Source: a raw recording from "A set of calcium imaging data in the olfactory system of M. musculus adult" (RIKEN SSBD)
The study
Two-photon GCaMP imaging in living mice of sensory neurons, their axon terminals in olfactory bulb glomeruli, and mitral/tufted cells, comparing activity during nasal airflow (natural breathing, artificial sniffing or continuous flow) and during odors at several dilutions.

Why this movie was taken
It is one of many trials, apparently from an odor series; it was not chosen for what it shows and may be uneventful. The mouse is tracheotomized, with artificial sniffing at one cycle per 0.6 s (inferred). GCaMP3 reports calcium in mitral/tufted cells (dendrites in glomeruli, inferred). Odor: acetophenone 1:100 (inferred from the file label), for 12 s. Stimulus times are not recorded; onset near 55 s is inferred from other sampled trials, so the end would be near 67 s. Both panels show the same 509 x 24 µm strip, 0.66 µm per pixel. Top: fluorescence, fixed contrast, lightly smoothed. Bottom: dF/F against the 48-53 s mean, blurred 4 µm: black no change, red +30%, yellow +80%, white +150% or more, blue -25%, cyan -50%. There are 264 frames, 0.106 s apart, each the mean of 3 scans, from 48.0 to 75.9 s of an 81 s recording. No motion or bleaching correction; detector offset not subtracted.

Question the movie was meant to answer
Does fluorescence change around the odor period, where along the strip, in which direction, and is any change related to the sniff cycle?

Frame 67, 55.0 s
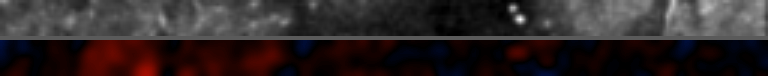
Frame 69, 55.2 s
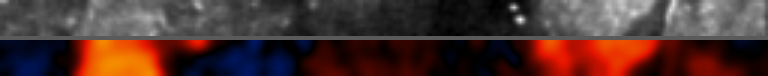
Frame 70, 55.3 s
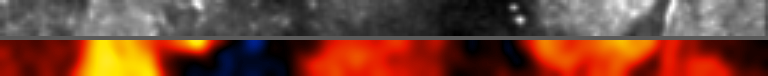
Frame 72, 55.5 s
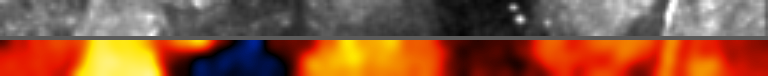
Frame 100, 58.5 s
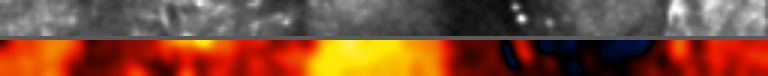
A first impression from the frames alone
The strongest responder reverses into glomerulus-wide suppression that outlasts the odor and removes its airflow rhythm. Seen: dendritic GCaMP3 reaches about 110% near 55.8-56.0 s, shrinks sniff by sniff, crosses baseline near 59.7 s and ends 16-17% low, flat and without rebound, while neighbors pulse. The suppressed area has the same sharp borders as the excited area, so the sign change belongs to one glomerulus-like unit. Per the summary, all four trials show it and each starts bright again, which disfavors permanent bleaching. Inference: sensory adaptation (depolarization block of axons included), presynaptic inhibition of terminals, postsynaptic inhibition or a calcium-dependent afterhyperpolarization of mitral/tufted cells. Loss of the airflow response as well as the odor response points to a step shared by both, but the pre-odor rhythm here was only about ±2%, so its absence is weaker evidence than the mean drop.

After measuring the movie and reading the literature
A strong odor responder drops below rest
In four of four repeats in one mouse, a patch of the brain's smell centre that responded strongly to an odor faded within about four seconds, fell below its resting level, and was still low when the recording ended about eight seconds after the odor should have stopped.

The tests that would settle the cause (no-odor trials, lower dilutions, sensory-terminal imaging, drug block) could not be run. What follows is one glomerulus-like domain in one mouse, four repeats.

A glomerulus gathers the axons of one receptor type, so a sharply bordered patch of mitral/tufted dendrites that changes as a unit reads out one sensory channel. In 4 of 4 trials this patch brightens by about 90-110%, fades over sniffs with a time constant of 1.4-1.7 s, falls below rest while the odor presumably continues, and stays low to the end, about 8 s after the inferred odor end. Excited and suppressed areas nearly coincide.

Three parts of the first description need narrowing. The patch is not strictly first in any trial: the right-hand domain leads by a frame or ties. It is clearly strongest in 3 of 4. It is not the only one to drop: the right domain also goes slightly negative, and the left neighbour undershoots after the odor and is still 7-10% low at the end in two trials. The patch differs by reversing during the odor and staying flat afterwards.

The sniff rhythm is small before the odor (2.1-2.4%, resolved in 3 of 4) and falls at least ten-fold after it in those three, to noise in two and just above noise in one, while neighbours still pulse. During the odor a 1.1-1.4% rhythm remains. Its phase follows the right neighbour in 4 of 4 and the extra signal is larger at the borders, which suggests stray light. But the rhythm ratio accounts for only about half to four fifths of the step, a residual rhythm survives correction in all trials, and the correction assumed a constant floor. Silence during the odor is therefore likely, not shown.

Bleaching is unlikely because the level is back at the next file's start, if files are in order; motion is about 1.3 um. Baseline slope in three trials may add a few percent, but trial 14 lacks it and drops equally.

Missing sensory input explains a flat, rebound-free low level best: glomerular habituation is peripheral and lasts minutes, and suppression often accompanies reduced glutamate. I give it 50%. Circuit inhibition is the main rival, since glutamate blockers abolish suppression. 

Adapting and biphasic responses are in print; nearest opened is PMC8059884. Left over as new is the below-rest period outlasting the odor with reduced airflow rhythm. The probable source paper and Lecoq 2009 could not be opened.

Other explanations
1. Postsynaptic or interglomerular inhibition: about 25%. For: strong neighbours during odor; glutamate blockers abolish MT suppression in PMC8578712; several domains undershoot. Against: level is lowest after neighbours stop responding, nearly flat for 8 s. 
2. Presynaptic GABA-B inhibition: about 8%. For: gates odor and airflow together. Against: MT suppression persists under CGP35348; 8 s is long (established knowledge). 
3. Afterhyperpolarization, synaptic depletion or other intrinsic change: about 10%. For: follows a large response; L's milder undershoot after its own response could be the same thing. Against: no measurable recovery in 8 s. 
4. Artefact (bleaching, focus, motion, hemodynamics, baseline drift): about 7%. For: pre-odor slope of -0.45 to -1.1 %/s in trials 11-13; L and RG also end low in trial 13; no reference channel. Against: trial 14 has no slope (-0.02) and drops equally; the low area is domain-shaped; dim and dark zones return near zero; gray level is restored in the next file if files are in order.

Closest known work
Nearest opened: PMC8059884: MT-dendrite glutamate and calcium; high concentration gives highly adapting responses; 3.5% biphasic pairs; suppression often with reduced glutamate. Left as new, from passages read: persistence below rest for about 8 s after a 12 s odor, with the clean-air rhythm falling too. 
PMC4585128 (opened): 30 s odor reduces later M/T responses for minutes, peripheral. Differs: tested by odor pulses, not by resting level or airflow rhythm. 
PMC8474650 (opened): 62/500 MT glomeruli with complex responses, 18/500 change polarity across repeated pulses. Differs: slow rise first, then suppression to later pulses. 
PMC8578712 (opened): MT suppression survives GABA-B block, abolished by glutamate block. Differs: pharmacology, not post-odor persistence. 
PMC13116878 (opened): basal glomerular calcium partly airflow driven. Differs: plug and toxins. 
PMC11908152 (opened): non-monotonic sensitive glomeruli from inhibition, not rapid adaptation. 
PMC5890244 (opened): strongest M72 ligand gives early stereotyped excitation; single units. 
PMC6666444, Lecoq et al. 2009 (not available; known from title and citing text): peripheral adaptation at high concentration, probably the closest precedent.

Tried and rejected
Bleaching: gray level 0.113 -> 0.210, 0.124 -> 0.193, 0.127 -> 0.195 from end of one file to start of the next (assumes order). Motion: puncta move about 2 display px, about 1.3 um, in a domain about 75 px wide. Sniffing stopped: L and Rn still pulse after the odor. 
Could processing make it? Three-scan averaging (0.106 s) cannot create a slow drop or hide 1.67 Hz. The 4 um blur spreads about 6 display px, so it affects borders, not mid-domain. The undetermined detector offset changes the percentages (gray-derived change is 1.9 times the decoded one), not the sign. Baseline choice (48-53 s, sloping in 3 of 4) can add a few percent. The excerpt ends at 75.9 s, so recovery time within the trial is unknown. 
Dropped from my first draft: 'post-odor rhythm at noise in all', 'L recovers within seconds' and 'one constant floor', which my numbers do not fully support.

